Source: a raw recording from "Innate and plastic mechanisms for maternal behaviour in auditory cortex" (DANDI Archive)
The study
Isolated mouse pups emit ultrasonic distress calls, and virgin females can learn to retrieve them while co-housed with a mother and litter. The authors imaged calcium in excitatory or inhibitory neurons of female auditory cortex during tones, pup calls and tempo-morphed calls, asking how much call sensitivity is innate and how experience and oxytocin shape it.

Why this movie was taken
It is one of many recordings following inhibitory neurons at baseline, 24 h before first retrieval, at first retrieval and 24 h after, with retrieval tested every 12 h. Here a co-housed C57BL/6 virgin is imaged in vivo 24 h before she first retrieved. Prototypical calls (the most common interval between syllables) were played; the session label lists calls 61f, j4a and js1. Sound times are not stored. One grey two-photon panel shows a calcium indicator (type not recorded) in inhibitory neurons; a cell brightens as calcium rises with firing. The clip is 59.14 s, 232 frames, about 0.26 s apart, from raw frames 102-335 of 1220. It has a 3-frame (0.8 s) running mean, light smoothing, fixed contrast and no motion or bleaching correction. Scale is unknown; the view may be rotated or mirrored. Nobody chose it for what it shows; it may be uneventful.

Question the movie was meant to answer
Does the brightness of inhibitory neurons change while pup calls are played, and if so in which cells and when?

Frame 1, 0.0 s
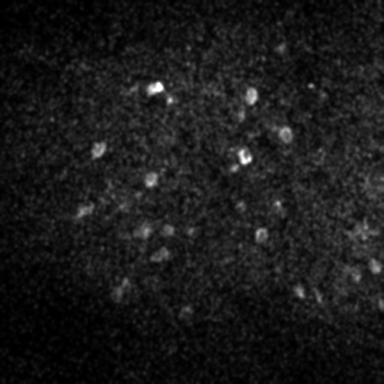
Inhibitory neurons of the auditory cortex are a sparse minority scattered among excitatory cells, which are unlabelled here, and this frame shows about two dozen of their cell bodies with wide gaps between them. In work on other mice, such interneurons receive thalamic and local excitatory input and release GABA onto their neighbours, setting how strongly and how precisely in time the cortex answers a sound. Some types silence pyramidal cells directly, while others inhibit fellow interneurons; the label does not separate them here. When a cell spikes, voltage-gated channels admit calcium, which the indicator reports within a fraction of a second and which then clears over roughly a second. The recording asks which of these cells respond to pup calls in a virgin that has lived with a litter but will not retrieve for another day.

Several somata are rings around a dim centre, as expected when the indicator stays in the cytoplasm and out of the nucleus, a pattern usually seen in healthy cells. A few cells already stand far above the rest, including one ring-shaped soma near the middle of the group. They may be firing or simply hold more indicator; one frame cannot separate these, so this is only the baseline for later change.

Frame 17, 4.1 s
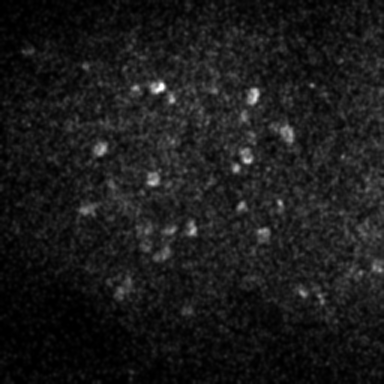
The ring-shaped interneuron near the middle of the group is coming down from a calcium rise that began before the clip. It loses about a quarter of its signal in the first 1.3 s and then sinks more slowly, still falling at 4.1 s. That answers the earlier doubt for this cell: much of its initial brightness was probably activity, not just extra indicator. Its firing has probably slowed or stopped, letting pumps and exchangers clear calcium, with the indicator's own unbinding stretching the fall. The brightest soma also dims over the first three seconds; its core is clipped at the display maximum, so the true loss may be larger.

As these two fade, a small, previously faint cell in the lower cluster climbs more than threefold between 2.3 s and 3.6 s and is still raised at 4.1 s, probably from a new bout of spiking. Its lower-cluster neighbour rises with it but is already falling by 4.1 s. A small cell at the edge of the view has its own brief rise, peaking near 2 s. A slight shift in focus could contribute, since nearby profiles also change shape. The cells are out of step, so the population is not rising together, and without sound times no change can be assigned to a call.

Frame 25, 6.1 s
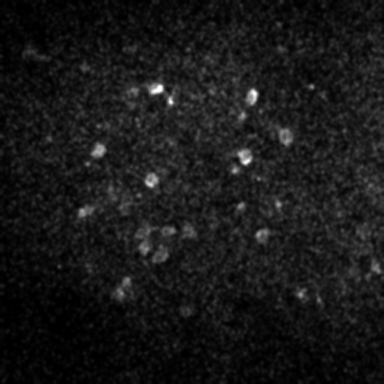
The small interneuron in the lower cluster has ended its calcium rise. It is still bright at 4.4 s, drops by 4.9 s and is a faint, broad profile by 6.1 s. A rise and fall within about two and a half seconds fits a brief spike burst followed by calcium clearance, although its broader outline means a change of focus may account for part of the loss.

As it fades, the ring-shaped soma with a small companion at its side recovers, mostly after 4.9 s, and stays up through 6.1 s. The companion does not follow, so this is probably that cell's own firing. Another lower-cluster soma, almost invisible at the start, now appears beside the oval cell there and doubles in brightness between 5.6 s and 6.1 s. It may be starting to fire, or the plane may be reaching it, because the tissue jumps sideways at 4.9 s and several somata sharpen into rings or narrow spots without a clear calcium rise. The brightest soma regains part of what it lost in the first seconds. Activity still looks cell by cell, with no shared rise that would suggest a common drive from a call.

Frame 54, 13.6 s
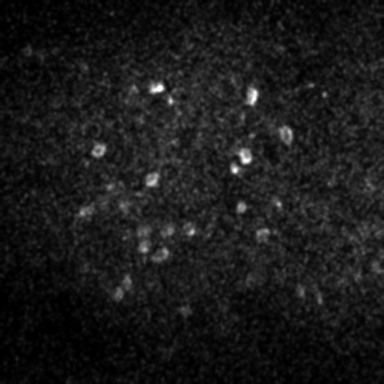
The small companion beside the ring-shaped interneuron now has a calcium rise of its own. It is faint at 6.1 s, peaks at 7.7 s, then fades in steps to near its starting level by 12.3 s, and is bright again at 13.6 s. Two separate bouts of spiking probably explain this, since the ring-shaped neighbour stays fairly high through the companion's fading.

A second cell behaves in a similar way. The newly visible lower-cluster soma rises sharply to a peak at 8.4 s, nearly disappears by 12.5 s and is strong again at 13.6 s, one of the largest changes relative to its own baseline. Two spike bouts fit, but a profile that was invisible at the start could also be moving in and out of the plane.

From 12.8 s the companion, the small soma below it and another lower-cluster cell all climb within half a second, the lower-cluster soma a little later. The ring-shaped neighbour has now been up for about eight seconds, too long for one brief burst, so it probably keeps firing. Four cells rising together makes a shared input possible, but most cells, including the brightest, do not join, and no sound time links it to a call.

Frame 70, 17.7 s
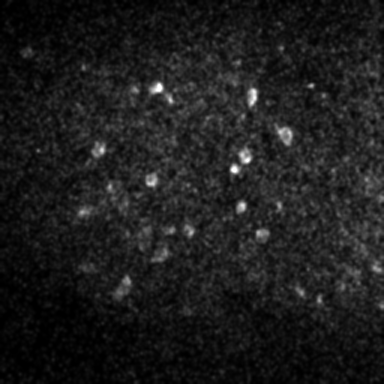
The companion and the small soma below it are now rising together for a second time. Both interneurons were raised at 13.6 s, the small soma already past its peak and the companion cresting at 14.1 s. The companion then climbs from 16.6 s and the small soma from about 17 s, both strongly by 17.7 s. Calcium clearing between two spike bursts would explain this. Two lower-cluster cells that were up at 13.6–14.1 s also faded, and one of them is climbing again with the pair, which makes a shared input more plausible.

The diffuse signal between somata, from unresolved processes, brightens across the whole field over the same second and is about a sixth above its usual level by 17.7 s. In other mice this neuropil signal follows the local field potential [PMC9950142], so the network around these cells is probably becoming more active, whether from a call or from ongoing cortical activity.

The ring-shaped neighbour does not follow: it stays bright to about 15.6 s and is somewhat dimmer by 17.7 s. The large oval soma is brighter at 17.7 s, but a process also becomes visible beside it, so focus may contribute.

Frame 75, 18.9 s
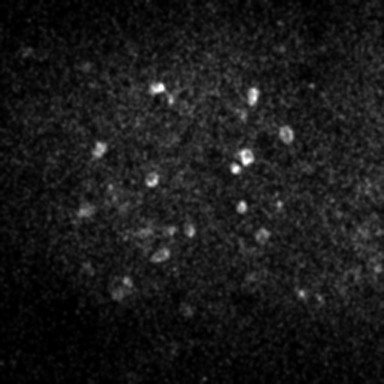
The ring-shaped interneuron is probably firing again. It brightens from about 17.9 s and stays high through 18.9 s, so its dimming at 17.7 s was a dip rather than the end of its long calcium rise. The companion and the small soma below stay raised for most of this second, and the companion is only slightly dimmer at the end. For the first time all three are high together, which fits overlapping input, although the ring-shaped cell joins later.

A small lower-cluster cell also jumps at 17.9 s, holds for half a second and is falling by 18.7 s, as a short spike burst would produce. These bursts ride on a brief field-wide rise of the neuropil signal, which crests at 17.7–18.2 s and is back near its usual level by 18.9 s, before the companion and small soma have cleared their calcium. A short network event reaching this subset of cells would explain the order; its trigger cannot be known.

Around 18.4 s the focal plane probably shifts: the large oval soma loses its visible process and becomes a clean ring, so its earlier brightening is weak evidence of firing. The ring-shaped cell began rising before this shift, which makes focus a less complete explanation there. Most other somata show no clear rise.

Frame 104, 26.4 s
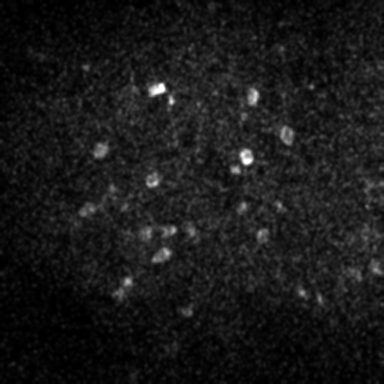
The companion and the small soma below it are ending their shared calcium rise, probably because both interneurons have slowed or stopped firing. Both dim through 20.2 s and are low by 21.5 s. A rebound follows in both at 23.6–23.8 s, weak in the small soma but about half as large as the earlier bout in the companion, and is nearly gone by 26.4 s. The diffuse neuropil signal has its own brief crest at 22.5–22.8 s, just before the rebound, so a second, smaller network event is plausible. Their matched time course adds support for shared input, though not for a call as its source.

Other cells follow slower courses. The upper soma of the pair beyond the lower cluster more than doubles between 19.5 s and 22.8 s and stays raised, and the oval soma at the base of that cluster brightens gradually to about 25 s. Repeated spiking would do this, with drift possible. The ring-shaped neighbour also goes its own way: it dips around 19.7 s and 21.5 s, then is bright at 26.4 s while the companion is faint.

The isolated soma on the opposite flank fades to 25.1 s and recovers about halfway. The brightest soma swells at 26.4 s after staying level, with its core too clipped to measure.

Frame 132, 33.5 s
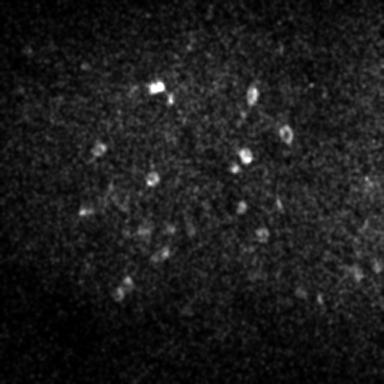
The ring-shaped interneuron probably has another bout of firing after a brief lull. Its calcium signal falls from 26.4 s to 28.4 s, climbs again by 29.4–30.0 s, is highest at 31–32.5 s and is only moderately lower at 33.5 s. A drop and recovery over a few seconds suits spiking that slows and resumes, although its outline also changes at 28.7 s, so focus may deepen the dip.

The companion is out of step: it brightens at 27.4–27.6 s while its neighbour falls, stays weak during most of the neighbour's recovery, and is modestly brighter at 33.5 s. The small soma below shows no matching rise at 27.6 s, which weakens the earlier case for a steady shared input to these two cells.

The oval soma at the base of the lower cluster loses its slow rise after about 31 s, and other somata there are fainter by 33.5 s. Their outlines change as well, so tissue drift explains this at least as well as reduced firing. The brightest soma is not steady either: it dims by 28 s and swells again from 32.3 s to 33.5 s. That may be a calcium rise, but its core is clipped and the tissue shifts at the same moment. No population-wide response appears.

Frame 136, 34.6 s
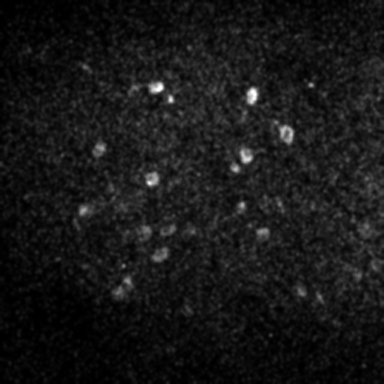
The interneurons show no clear new bout of firing over this second; most of the change probably comes from the tissue moving through the focal plane. The large oval soma becomes a broader, brighter ring, and from 34.3 s a fine process reappears beside it, as it did at 17.7 s. Meanwhile, lower-cluster somata that were blurred resolve into rings, and the small soma below the companion shrinks to a spot. Cells sliced at a new depth would change in these opposite directions together.

The ring-shaped interneuron dims between 33.5 s and 34.1 s, then levels off with its dark nucleus showing, and the brightest soma loses at least a third of its signal by 34.6 s after its brief swelling. Calcium clearing after firing would do this in both, but a new section through each cell would look the same. The companion also dims slightly. The elongated soma across from the bright pair brightens steadily and fills in, making it the best candidate for a real calcium rise, though focus could produce that too. No call-driven response can be claimed here.

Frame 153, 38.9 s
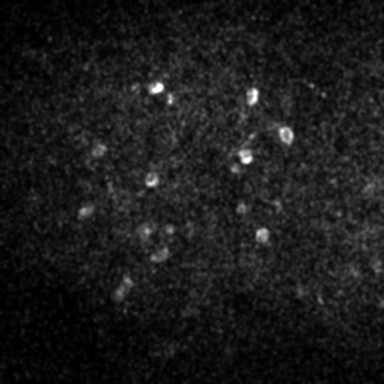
The companion beside the ring-shaped interneuron is probably ending its modest calcium rise as firing slows. It dims mostly between 34.6 s and 36.9 s and stays weak, while its neighbour remains bright, so the two cells still behave independently. The small soma below flickers and ends fainter, too unsteadily to revive the case for shared input.

A soma beyond that one, at the near edge of the lower cells, brightens gradually and is clearest at 38.1–38.9 s. Accumulating calcium from repeated spikes could do this, but it also fills out as neighbours change shape, so refocusing is equally plausible.

The elongated soma does not sustain its earlier brightening and opens into a ring, which weakens it as a candidate for firing. The large oval soma's curved process, probably a dendrite, comes into view toward the ring-shaped cell; that shows depth drift, not a synapse. A thin bridge at 36.9 s suggests that the bright pair's smaller member may be a process of the larger. No population-wide response appears.

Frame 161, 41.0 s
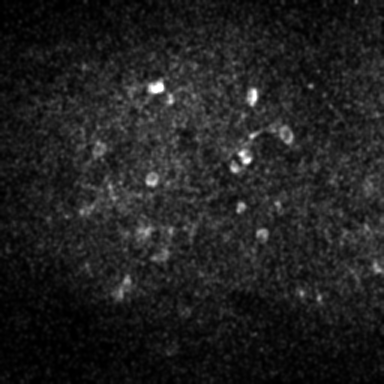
The whole imaged network is probably becoming more active: the diffuse signal between somata brightens across the entire field, not just on one flank. This neuropil signal comes from unresolved processes. It has a small crest at 39.4–39.7 s, sinks, and then jumps to almost 40% above its usual level at 41.0 s, still climbing. A stray-light leak would lift dark and labelled regions equally, but here the gain is several times larger over labelled tissue than over the dark margins.

The small soma below the companion brightens to 39.9 s, falls back by 40.7 s and is only starting up again at 41.0 s. The companion makes a weaker bump at 40.2 s and then rises clearly at 41.0 s. Both therefore move with the diffuse signal, which favours a shared input over separate spiking. The ring-shaped cell instead sinks from 39.4 s to 41.0 s.

The plane is also moving. The large oval soma dims into a thin ring while the process beside it grows clearer and reaches toward it, and a cell on the opposite flank breaks up into fine threads, as neurites would. At 39.7 s the process seems to meet the ring-shaped cell instead, so my assigning it to the oval soma is less certain.

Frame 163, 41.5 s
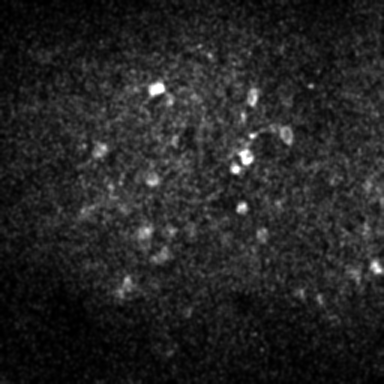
A brief surge of activity is sweeping the imaged network, and the companion, the small soma below it and the ring-shaped interneuron enter a bout of firing with it. The neuropil signal reaches its peak at 41.5 s, about half again its usual level over the whole field. The companion jumps by 41.2 s and the other two climb through 41.5 s, when all three stand well above their 41.0 s level. A small cell at the edge of the view more than doubles, and the bead on the process near the ring-shaped cell flares too. The 0.8 s averaging blurs who truly started first.

This is the nearest thing to a population response so far, but it recruits cells selectively: the round, oval and elongated somata gain nothing above the brighter surroundings. Focus is still moving, since the elongated soma opens into a ring and the round soma loses its sharp rim. A depth change alone would not raise diffuse signal and this particular set of cells together so quickly, although it may add to it. A call could be the trigger, but so could a spontaneous network event or, if the mouse was awake, a twitch; in other mice such twitches engage a subset of auditory cortex neurons and can themselves be evoked by sound [PMC13326863].

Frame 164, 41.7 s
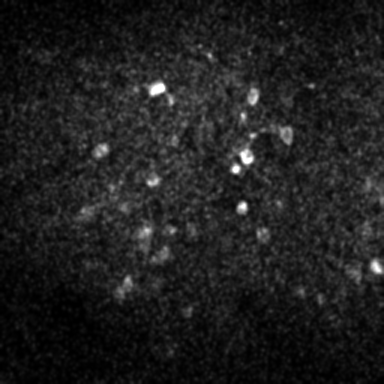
The surge in the surrounding network is already subsiding, while the interneurons it recruited still hold their calcium. The neuropil signal drops by about half of its rise in a single step, yet the companion and the ring-shaped cell stay about as bright as at 41.5 s, and the small soma below them is slightly brighter and fuller. The small cell at the edge of the view also gains a little more. Bulk calcium in a soma clears more slowly than in thin processes, so lingering somata after a short network event are expected, and this plateau cannot show whether the cells are still firing. Successive frames also share most of their averaged data.

The bead on the nearby process dims with the diffuse signal, which could be fast clearance in a thin neurite or a small depth change. The round soma on the opposite flank turns from a filled disc into a crescent, and the isolated soma there gains a sharper, divided outline, as a plane nearer their nuclei would produce.

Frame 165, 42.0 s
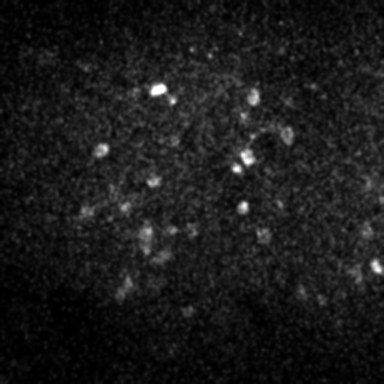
The network surge is over, and the three interneurons it recruited have stopped climbing. The neuropil signal is back within a few percent of its usual level, about a second after it took off, while the ring-shaped cell, its companion and the small soma below remain far above theirs, each only about a tenth dimmer than at 41.7 s. Their calcium may be just starting to clear, a step behind the diffuse signal.

The tissue also moves: somata across the field shift together by a fraction of a cell width, one of the larger jumps of the clip, the companion changes outline, and the nearby process and its bead fade. A new depth could therefore explain part of the dimming without any change in firing. The round soma on the opposite flank closes from a crescent into a fuller ring, and a faint soma among the lower cells becomes more distinct, which could be refocusing or a late response. The small cell at the edge of the view is still bright but past its peak.

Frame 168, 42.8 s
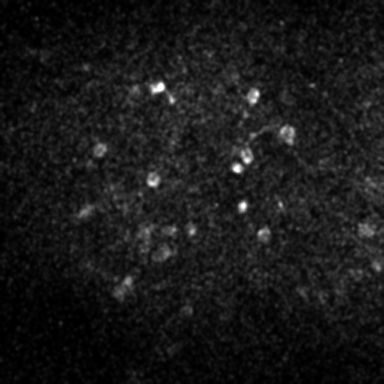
The three interneurons of the shared bout are now separating. The ring-shaped cell falls by about a third from 42.0 s and opens around its dark nucleus, while its companion recovers to its peak, and the small soma below holds but narrows. The companion's persistence argues against the joint calcium clearance I suspected at 42.0 s. The ring-shaped cell may be clearing calcium, but a section through its nucleus would look the same.

Two other cells rise late, after the network surge has passed: a small lower-cluster cell climbs through this second, and a soma near the edge of the view, faint before, is now clearly visible. Delayed recruitment is possible, but both profiles are easily lost from the plane. The small cell at the very edge falls steeply within about a second of its rise, as after a short spike burst.

Refocusing is clearly under way: the round soma on the opposite flank closes into a clean ring, the isolated soma there dims into one, and the oval soma brightens as its rim sharpens. The curved process now runs continuously into the oval soma, so it probably is that cell's dendrite after all. A thin bridge likewise reappears between the bright pair, supporting a soma with its process.

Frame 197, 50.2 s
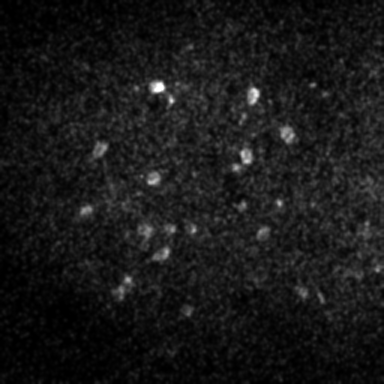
The companion and the small soma below it have ended their shared bout and are clearing calcium together. Both fall sharply between 43.0 s and 44.5 s and then stay low, apart from a modest rebound of the companion near 45.3 s. The joint clearance I doubted at 42.8 s therefore did come for these two, just later. Their matched rise and fall, as near 18 s, make an intermittent shared input more plausible, though the source could still be a call or ongoing cortical activity.

The ring-shaped interneuron does the opposite: it climbs from about 44.5 s, peaks at 47.6–48.9 s and is clearly dimmer by 50.2 s. Its nucleus stays dark as its rim brightens, so renewed firing explains this better than a section missing the nucleus. Inhibition between these cells could produce such alternation, but that is only a guess.

The soma near the edge of the view that appeared at 42.8 s stays up for about five seconds and fades by 48 s. Prolonged firing fits that span, although a slow change of depth could hold it in view. Drift does continue: the oval soma's dendrite disappears and its ring fills in. The brightest soma grows gradually, and the neuropil shows no further surge.

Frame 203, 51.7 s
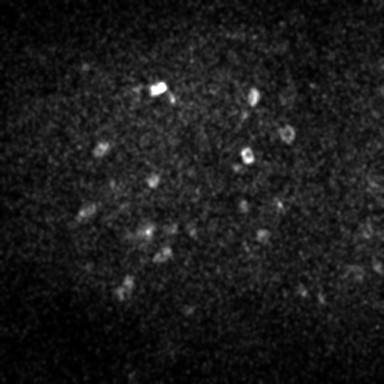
The ring-shaped interneuron has probably resumed firing after only a brief pause. Its rim brightens from about 50.9 s and is strongest at 51.7 s around a clearly dark nucleus, so the dimming at 50.2 s was a dip rather than the end of its calcium rise. Its companion fades slightly by 51.7 s and the small soma below stays weak, so the input or intrinsic drive behind this bout is not shared with them.

Other cells do rise in the same second. The brightest soma grows by about a third and the isolated soma on the opposite flank by about as much, and a diffuse soma in the lower cluster gains a compact bright spot by 51.2 s that lasts to 51.7 s. Spiking could produce all of these, but so could a new section: the oval soma dims into a thin ring, the round soma shrinks and loses its dark centre, and the tissue jumps sideways at 51.2 s. The brightest soma's core is clipped and its smaller partner lengthens toward it, so firing and focus cannot be told apart there. The neuropil shows no surge, and no population-wide response appears.

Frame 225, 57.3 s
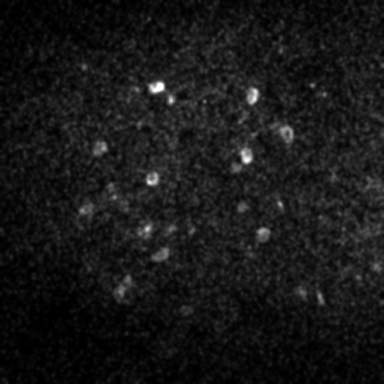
The ring-shaped interneuron probably keeps firing through most of this interval, because its calcium stays raised for more than five seconds, far longer than one brief burst should last. It dips around 53.0 s, is highest from 54.0 s to 55.3 s, and then declines steadily to 57.3 s, when part of its rim looks weaker; calcium is probably clearing, though a new section could add to the loss. Its companion flickers faintly, and the small soma below stays low, so neither joins this bout.

The round soma on the opposite flank regains its dark nucleus by 52.7 s, dims around 55.6 s, and ends as a bright, clean ring. Modest firing is possible, but a plane returning to its nucleus explains much of this.

The lower-cluster bright spot is gone by 52.7 s, but its soma brightens again, as strongly as before, at 55.0–55.6 s, together with the oval soma below it and the isolated soma. A brief shared input to these lower cells is possible; a shift that brings them into focus together is equally so. The oval soma's dendrite near the ring-shaped cell also comes and goes, extending close to it at 56.3 s, which confirms continuing depth drift but shows no contact.

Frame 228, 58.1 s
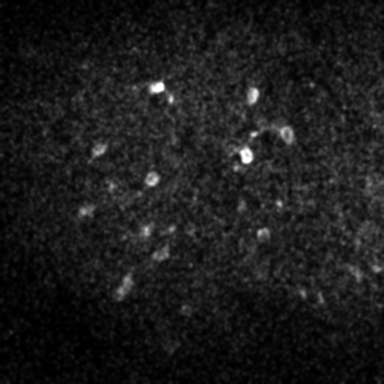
The ring-shaped interneuron is probably still firing, and calcium in its cytoplasm is rising again rather than clearing. It brightens steadily from 57.3 s, by about half, and at 58.1 s its rim encircles a small dark nucleus. The decline to 57.3 s was therefore a dip, not the start of lasting clearance. Its companion shrinks to a spot and the small soma below stays low, so neither joins in. The upper soma of the pair beyond the lower cluster does climb over the same second, and the diffuse neuropil signal moves from slightly below to about a tenth above its usual level, so a small network event may be under way.

The tissue is moving in depth at the same time, which weakens the case for firing. The oval soma's dendrite emerges over the same second as a continuous arc ending in a bright bead near the ring-shaped cell, while the oval soma itself changes little. The bead could hold local calcium, but it has come and gone with focus before. On the opposite flank the round soma dips at 57.9 s and recovers, and the isolated soma becomes elongated, as new sections would.

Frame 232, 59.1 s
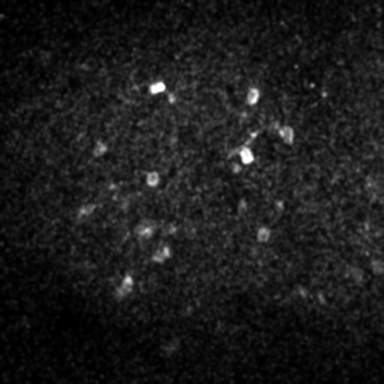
The ring-shaped interneuron ends the clip with its calcium still high, probably because it is still firing. Its soma stays bright throughout this second, with no sign of clearance, while the small profiles around it remain weak.

The oval soma's dendrite does not end at the bead, as I described at 58.1 s. By 58.4–58.6 s it continues past the shoulder of the ring-shaped cell and out the other side, then breaks into segments by 59.1 s. A dendrite cannot grow that fast, so the plane is sliding along it. A process passing so close could also have contaminated some earlier changes beside the ring-shaped cell.

Lower down, the upper soma of the pair beyond the lower cluster keeps climbing and ends about half again as bright as at 58.1 s, and the oval soma at the base of the cluster gains a brighter end. The round soma and the isolated soma dim. Spiking is plausible in the first, though refocusing could explain all of these. Across the clip, strong calcium rises are confined to a few cells, and the only field-wide event is the brief neuropil surge at 41.0–41.7 s, with weaker ones near 18 s, 22.6 s and 39.5 s. Without sound times none can be tied to pup calls.

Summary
Inhibitory neurons of auditory cortex turn synaptic drive into spikes and GABA release, limiting how strongly their neighbours fire. Spiking admits calcium, which the indicator reports with a slower decay. Here large somatic rises were confined to a few cells, but they were not all independent of the tissue around them. The diffuse neuropil signal, from unresolved processes, surged across the whole field at 41.0–41.7 s, to about half above its usual level, with weaker crests near 18 s, 22.6 s and 39.5 s. The small companion and the soma below it rose together near 13.5 s, from about 17 s until about 21 s, and from 41.0 s until 44.5 s, and followed the neuropil within about half a second. The ring-shaped interneuron fell from an initial peak until 4.4 s, then had long or repeated rises for most of the clip, ending high at 59.1 s; it joined the pair near 18 s and 41.5 s but otherwise followed its own course. Small lower-cluster cells had brief rises near 4, 8, 14 and 18 s, and a cell at the edge of the view near 2 s and 41.7 s. The brightest soma also rose and fell, with its core clipped. Depth drift repeatedly changed somata into rings and revealed a dendrite, so many smaller changes remain uncertain.

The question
The movie answers partly. Some inhibitory neurons do change brightness: most clearly the ring-shaped cell, its companion, the small soma below, a few lower-cluster cells and the edge cell. All three central cells are high at 18.9 s and 41.5 s; at 42.8 s only the companion and small soma; at 59.1 s only the ring-shaped cell. The 41.0–41.7 s event is the nearest to a population response: the neuropil brightens everywhere, but only a subset of somata joins, while the round, oval and elongated ones do not. Whether calls caused any of this is not answered at all, because sound times are missing. Nor can it show an effect of co-housing: similar neuropil surges, some larger relative to baseline, occur in another recording of this stage, in a second mouse, and in this mouse at pup-naive baseline.

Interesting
The companion and small soma rise and fall together despite lying apart (correlation 0.74 over the clip), and this survives removing what they share with other somata and the neuropil (0.73). Focus is therefore an unlikely full explanation, though they diverged at 27.6 s. Shared input or coupling is possible; in cortical slices, gap junctions link interneurons within and between firing classes [PMC5511827]. I am fairly sure of the pairing, less of its cause. Paired recordings and subtype labels would test it.

Both cells also track the neuropil over the first 40 s, before the large surge (correlations 0.45 and 0.52), while the round, oval and elongated somata do not. Neuropil signal follows the local field potential in other mice [PMC9950142], so these two may be driven by network events that other interneurons ignore. Calls, spontaneous activity or, in an awake mouse, twitches, which sound itself can evoke [PMC13326863], could each trigger them. Confidence is moderate; sound times with video of the face and body would separate these.

The ring-shaped cell stays high or rises again while the companion is low, notably at 47.6–48.9 s and 57–59 s. Overall their signals are simply uncorrelated, so different inputs explain this more easily than mutual inhibition; confidence is low. Stimulating one cell while imaging the other would help.

